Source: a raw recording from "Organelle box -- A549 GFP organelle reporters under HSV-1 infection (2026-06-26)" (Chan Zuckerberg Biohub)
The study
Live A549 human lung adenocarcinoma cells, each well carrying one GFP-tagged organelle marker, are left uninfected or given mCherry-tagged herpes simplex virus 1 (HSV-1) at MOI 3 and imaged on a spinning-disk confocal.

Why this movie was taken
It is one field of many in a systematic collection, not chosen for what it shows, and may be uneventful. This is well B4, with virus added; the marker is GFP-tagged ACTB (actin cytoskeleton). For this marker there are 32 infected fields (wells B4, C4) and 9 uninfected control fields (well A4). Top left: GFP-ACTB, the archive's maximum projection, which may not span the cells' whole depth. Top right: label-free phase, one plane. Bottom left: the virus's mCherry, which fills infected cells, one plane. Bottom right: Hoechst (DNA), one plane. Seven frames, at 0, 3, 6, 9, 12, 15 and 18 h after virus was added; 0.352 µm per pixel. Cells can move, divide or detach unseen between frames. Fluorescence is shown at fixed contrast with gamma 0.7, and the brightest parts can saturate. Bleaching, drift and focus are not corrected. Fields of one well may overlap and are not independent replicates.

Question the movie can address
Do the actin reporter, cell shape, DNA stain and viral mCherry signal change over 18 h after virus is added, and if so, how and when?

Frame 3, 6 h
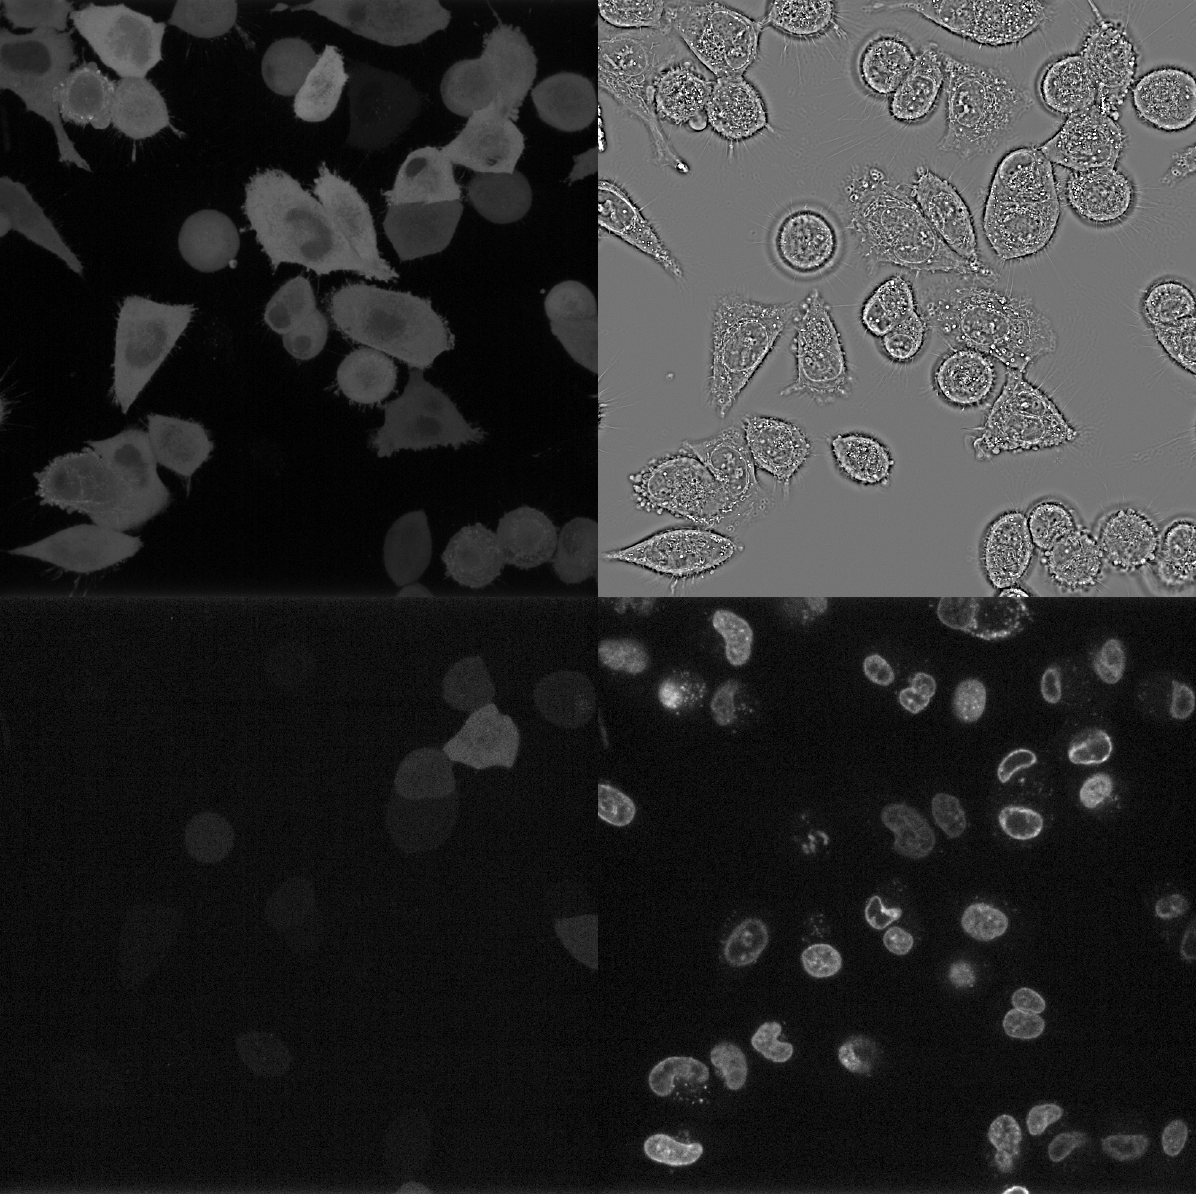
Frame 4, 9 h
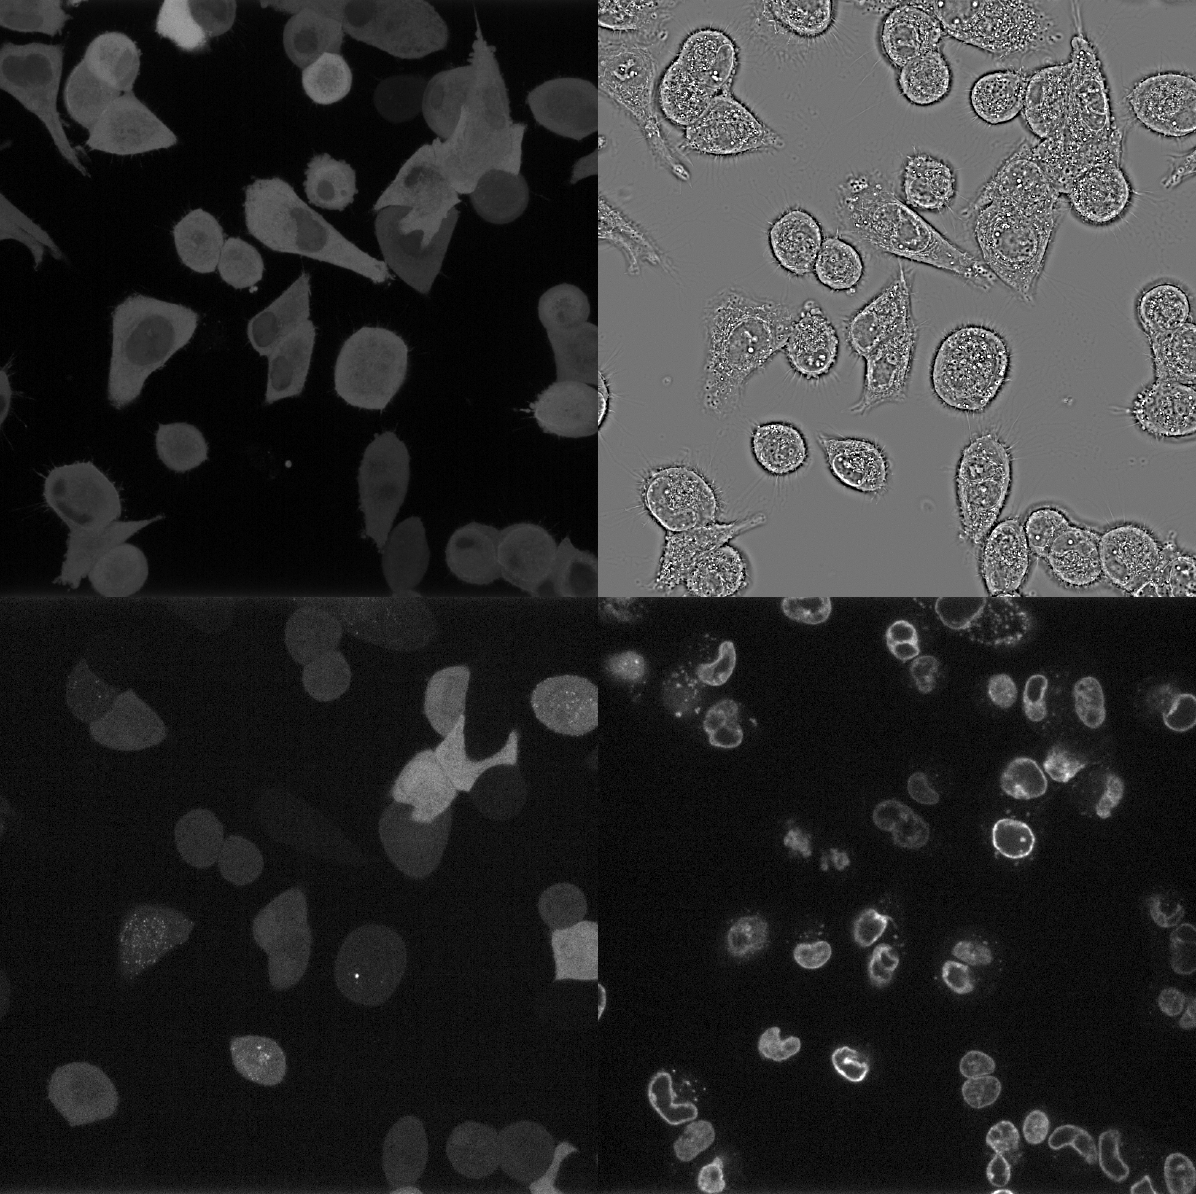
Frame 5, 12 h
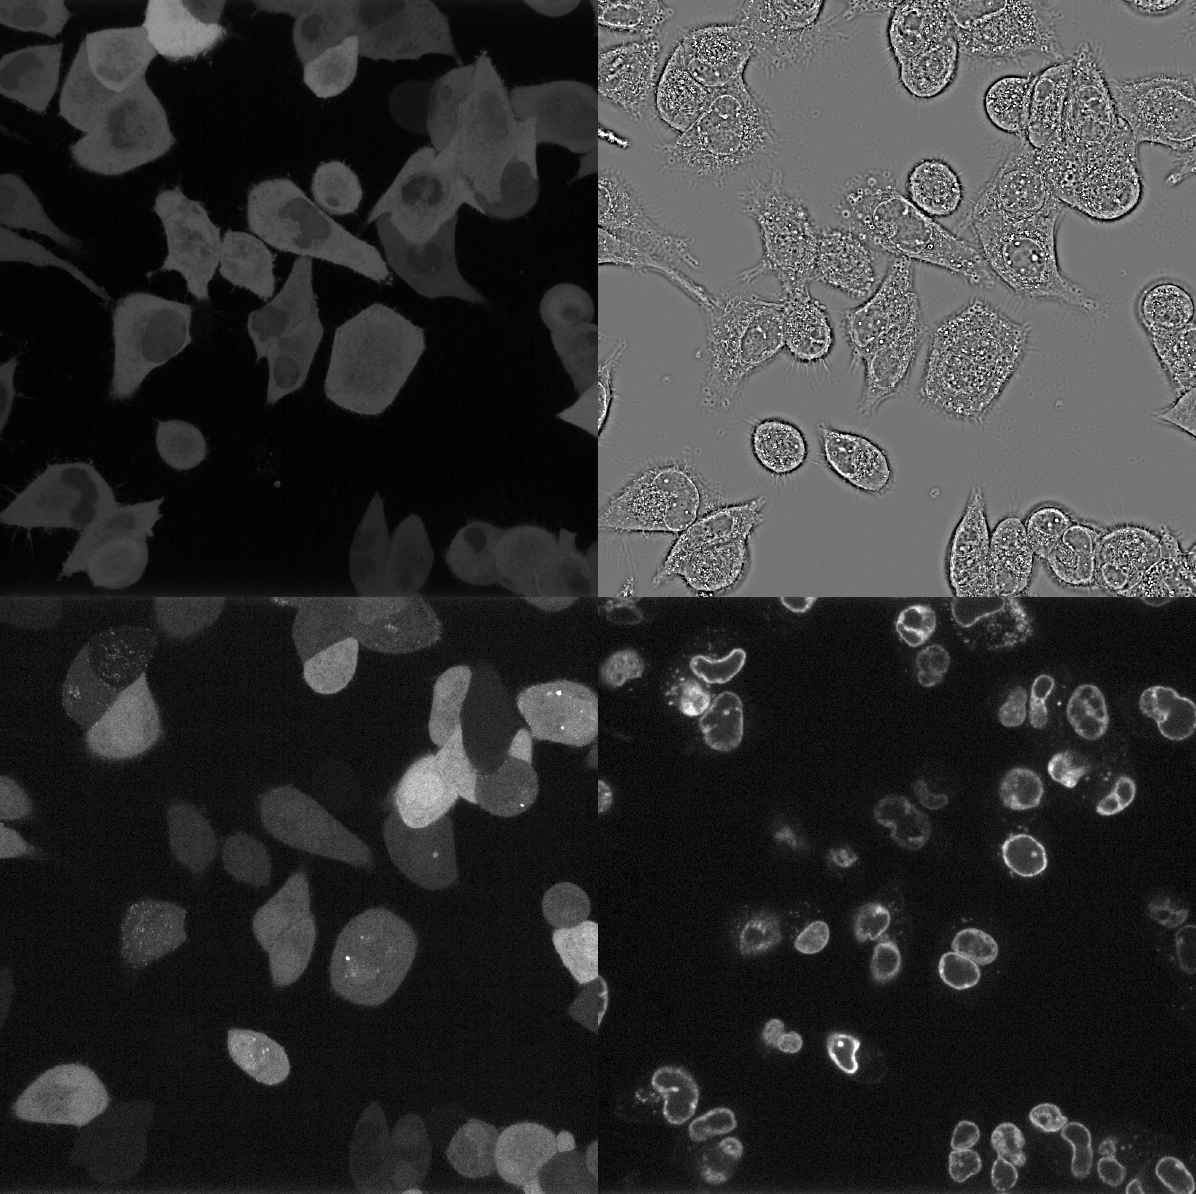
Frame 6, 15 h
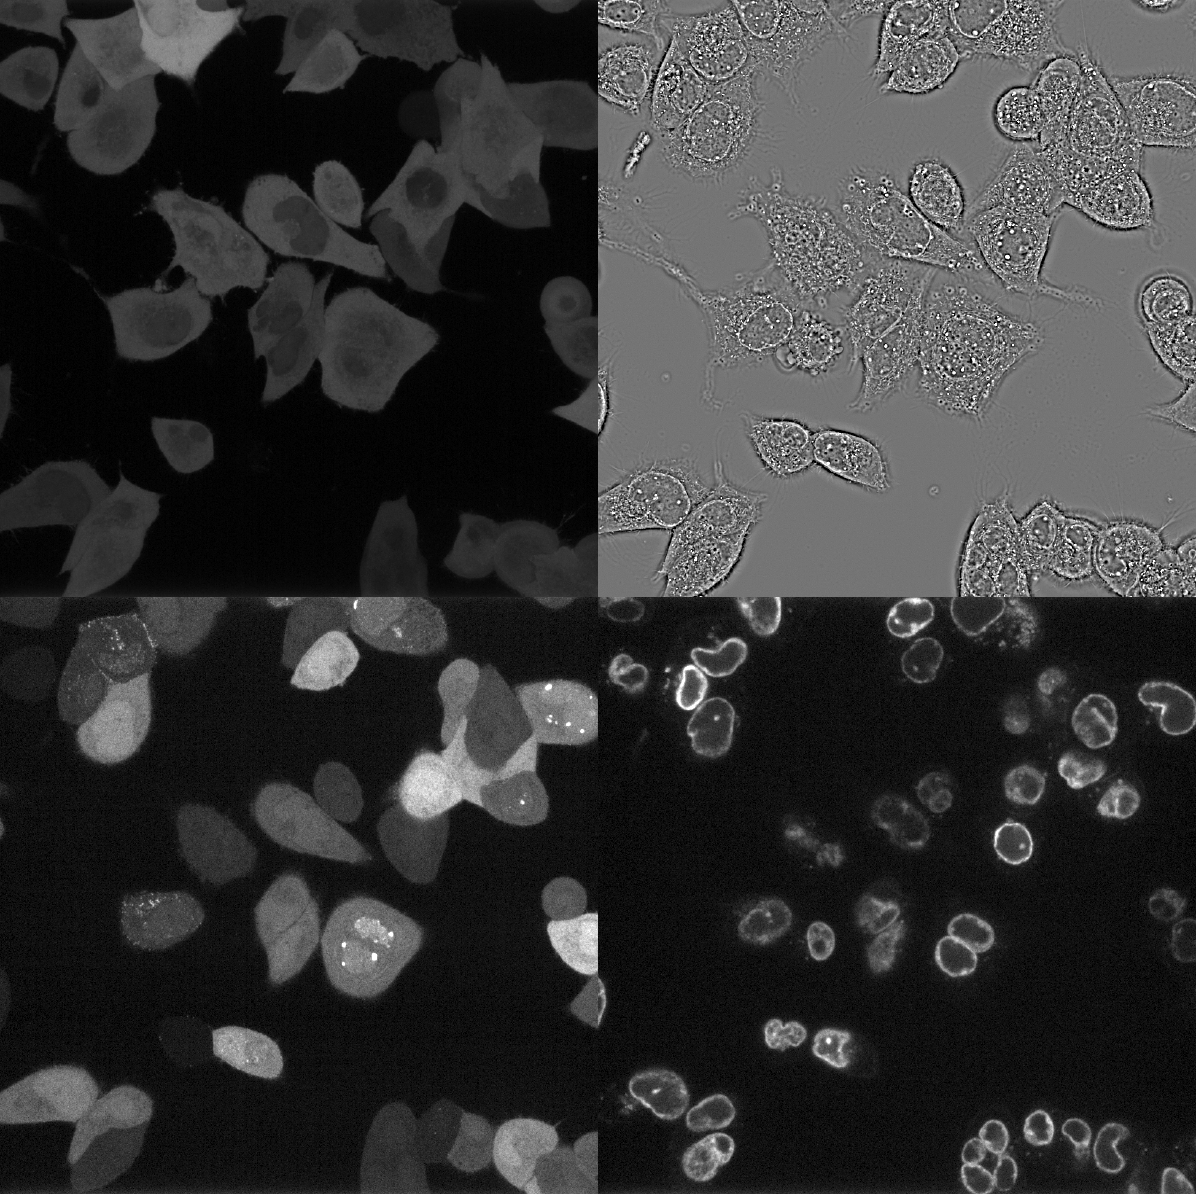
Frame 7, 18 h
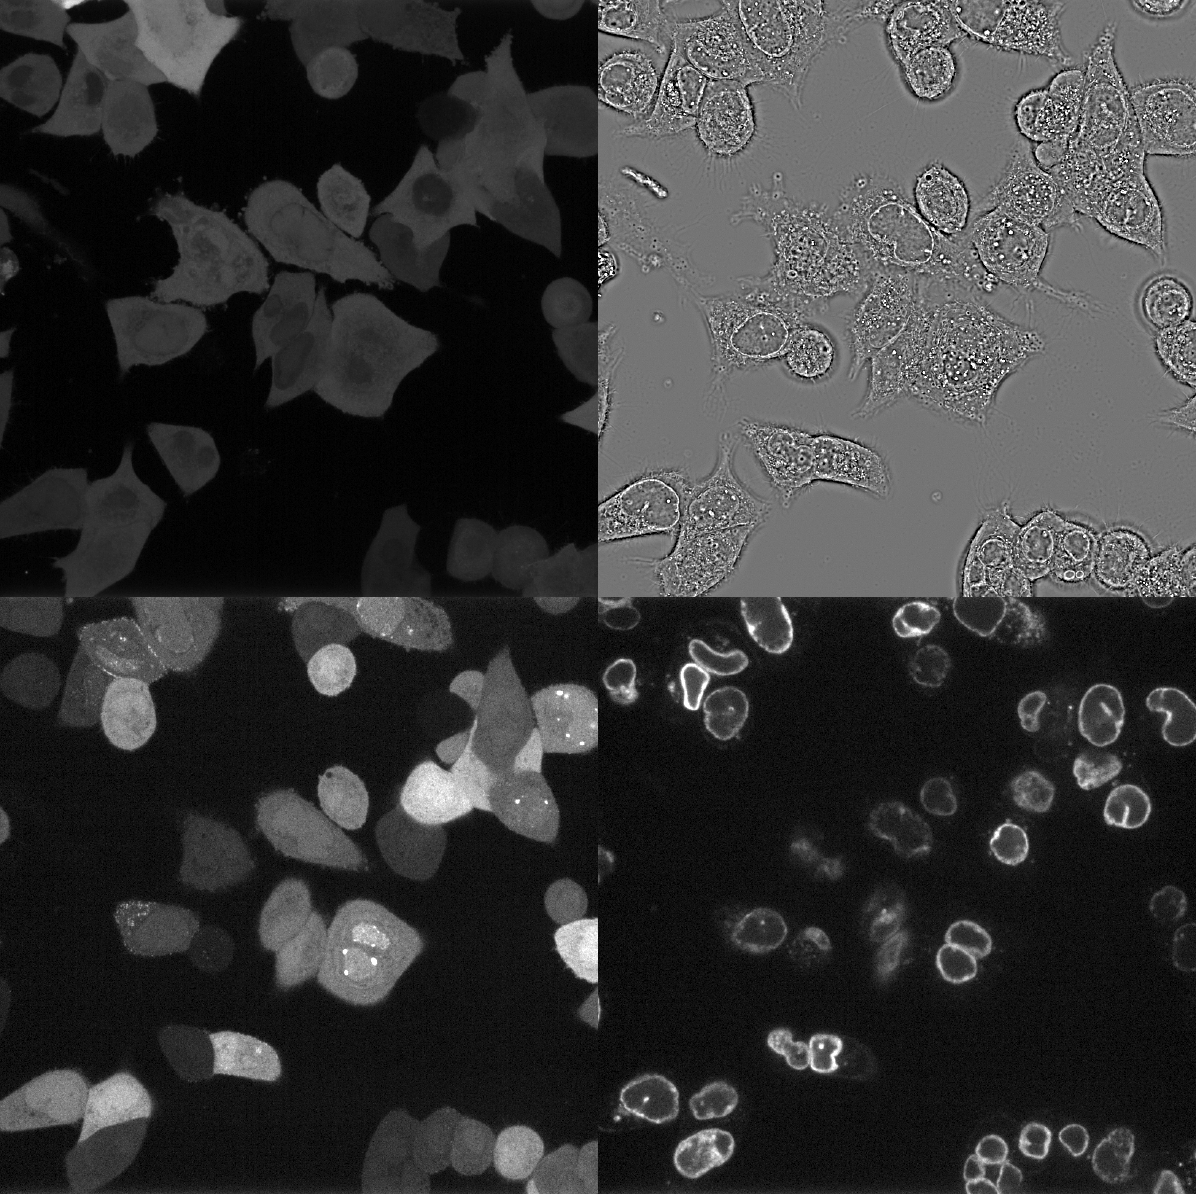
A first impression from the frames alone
An early mCherry-positive cell stays dim while its nucleus becomes sharply hollow. Seen: this cell is among the first positives at 6 h, yet it remains much dimmer than its neighbours through 18 h, while its Hoechst forms a clean ring from 9 h. Adjacent cells that started at a similar time become the brightest in the field. Established: replication compartments displace host chromatin and expression varies widely between single infected cells. Inference: onset time, rate of reporter accumulation and nuclear remodelling appear uncoupled. Possible causes are a restricted late-expression state, stronger host shutoff of protein output, or a variant genome that expresses little mCherry.

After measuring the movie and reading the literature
Hollow nucleus in a dim virus-infected cell
One herpes-infected cell's DNA formed a clear ring by 6 hours, yet its red virus marker levelled off at about an eighth of its touching neighbour's, and in four fields the amount of red marker was at most a weak guide to how hollow an infected nucleus looked.

Herpes replication pushes host chromatin to the nuclear edge, so Hoechst shows a ring, while the virus's mCherry fills the cell. In one cell here the two signs disagree.

What cannot be tested comes first: there is no 3D mCherry, viral-DNA or late-protein stain, and the mCherry promoter is not given. The cause of low output is therefore open.

The observation is real. The dim cell and its touching neighbour both turn positive at 6 h. By 18 h they read 93 and 754 units. The neighbour's continued rise argues against bleaching. Cytoplasm and nucleus of the dim cell are both dim, and its ring is sharply focused, so a thin or missed cell is unlikely but not excluded. Its nucleus ranked first for hollowness at 3, 6 and 9 h (1 of 36, 33 and 34); 0 of 350 uninfected nucleus measurements reached its 3 h score.

It is not exceptional overall: 19th-46th percentile for mCherry among positive nuclei, though second lowest at 18 h of 18 tracked cells positive at 6 h. Two touching cells in another well are dimmer still, 31-33 units at 18 h, with rings.

The reader inferred that onset, accumulation and nuclear change are uncoupled. Amount and hollowness are at most weakly associated among positive nuclei: rho -0.01 to 0.14, n 82-110 per time, and 0 of 16 within-field tests at p<0.05. Confidence limits allow up to 0.34, and the score is noisy (successive-frame rho 0.52-0.67), so independence is not proven. Onset is coupled: rho 0.51 in 37 tracks, 0.41 in 27 under tighter linking. The dim cell's early hollowing is not the rule; mCherry appeared first in 18 of 37 and hollowing first in only 2. Frames are 3 h apart.

Could processing create it? Display gamma was undone and mCherry did not saturate. mCherry and Hoechst are single planes, not projections, so the ring is not a projection effect, but sampled plane, segmentation and missed contents could blur the population correlation. Fields compared did not overlap detectably.

The best account is ordinary variation in viral output over a nuclear change that reaches a similar endpoint. A lasting mCherry-null virus class is disfavoured: 0 of 61, 54 and 53 hollow nuclei were negative at 12, 15 and 18 h, though 3 of 33 were at 9 h. Evidence for a discrete low state is contradictory.

The nearest paper opened links marginalisation with compartment growth (PMC6832731); variation in timing, rate and level is known. What remains new is a small per-cell comparison, limited to four fields.

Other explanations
1) Thin cell/wrong plane, about 5%: sharp Hoechst ring puts the plane in D's nucleus; whole visible cell is dim. Not excluded without 3D. 2) Identity swap, about 3% from 6 h, about 10% for the 3-6 h link: followed by shape, dimmer GFP and nucleus. 3) Bleaching as sole cause, about 2%: U rises throughout. 4) Spill from U would brighten D. 5) Segmentation/focus score produces the weak correlation: partly likely (about 25% contribution), because the hollow score is noisy; it cannot create D's visible ring. 6) Reporter-poor variant or mixed genomes, about 7%: 0 of 61, 54 and 53 hollow nuclei had mCherry <10 at 12, 15, 18 h (against: 2 of 10 at 6 h and 3 of 33 at 9 h did), so no lasting mCherry-null class, but a low expresser is not excluded. 7) Stronger host shutoff, about 20%, and 8) restricted late expression, about 25%: sub-causes of the best explanation, both untested. D's GFP is not a usable shutoff measure (projection, overlap by U). 9) Early hollowing itself lowers output, about 3%: n 13 v 31, p 0.68. 10) A discrete low-output state, about 10%: log-mCherry BIC favours one component at 15 h (273.1 v 276.5) but two at 18 h (284.2 v 278.0), so undecided.

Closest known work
NEAREST OPENED, PMC6832731 (passages): live Hoechst plus EYFP-ICP4 HSV-1; chromatin marginalisation is concurrent with growth of the replication compartment. Same nuclear change; what differs is a per-cell comparison with cell-filling reporter amount, not seen in the passages read. PMC5671993 (opened): mCherry HSV-1, Hoechst-based tracking, per-cell mCherry curves and >3 h onset spread; no hollowing score seen. PMC6570482 (opened): single-cell timing, rate and level vary widely; no hollowing comparison seen. PMC12153267 (opened): a low late-protein sorted subpopulation has obvious nuclear but barely any cytoplasmic virions; a parallel for advanced nuclear phase with low late protein, fixed and sorted rather than tracked. PMC10374626 (opened): heterogeneous viral proteins and replication-compartment classes. PMC10901367 (opened): dual-reporter onset heterogeneity. PMC7948757 (opened): staged reporter virus, chromatin displacement as background. PMC5138200 (opened): number of genomes initiating expression did not track progeny yield. PMC6070287 (abstract only): translation shutoff then recovery. Left as new: only the per-cell comparison in these 4 fields.

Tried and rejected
Went against my first reading: (a) hollowing preceding mCherry is not the rule: of 37 tracks with both onsets, hollowing came first in 2, in the same frame in 17 (including D at the stated thresholds), mCherry first in 18; D's lead rests on one 3 h score, 1.18 v control maximum 1.11, and detection limits matter. (b) Onset v final mCherry (-0.31, p 0.035, 45 tracks) falls to -0.26, p 0.08 in 44 infected cells and -0.23, p 0.21 in 32 tighter tracks; dropped. (c) Onset coupling weakens on tighter linking including non-hollowing cells (rho 0.33, p 0.065); in 27 with both onsets 0.41, p 0.03. (d) Hollow score reliability only 0.52-0.67 (all). (e) Bright nuclei also lack rings: 10 of 52 above-median-mCherry nuclei at 18 h have ratio <1. (f) B_4_10 at 9 h gave the largest field-level rho, 0.44, p 0.08, n 17. An earlier draft's total of 116-119 hollow nuclei was wrong; corrected counts are 61/54/53 by time. The first overlap test failed its positive control and was replaced. Neighbour S at 9 h matched a wrong object and was discarded. Uninfected fields show nominal ratio-mCherry correlations at background (up to 0.52). No multiple-test correction.

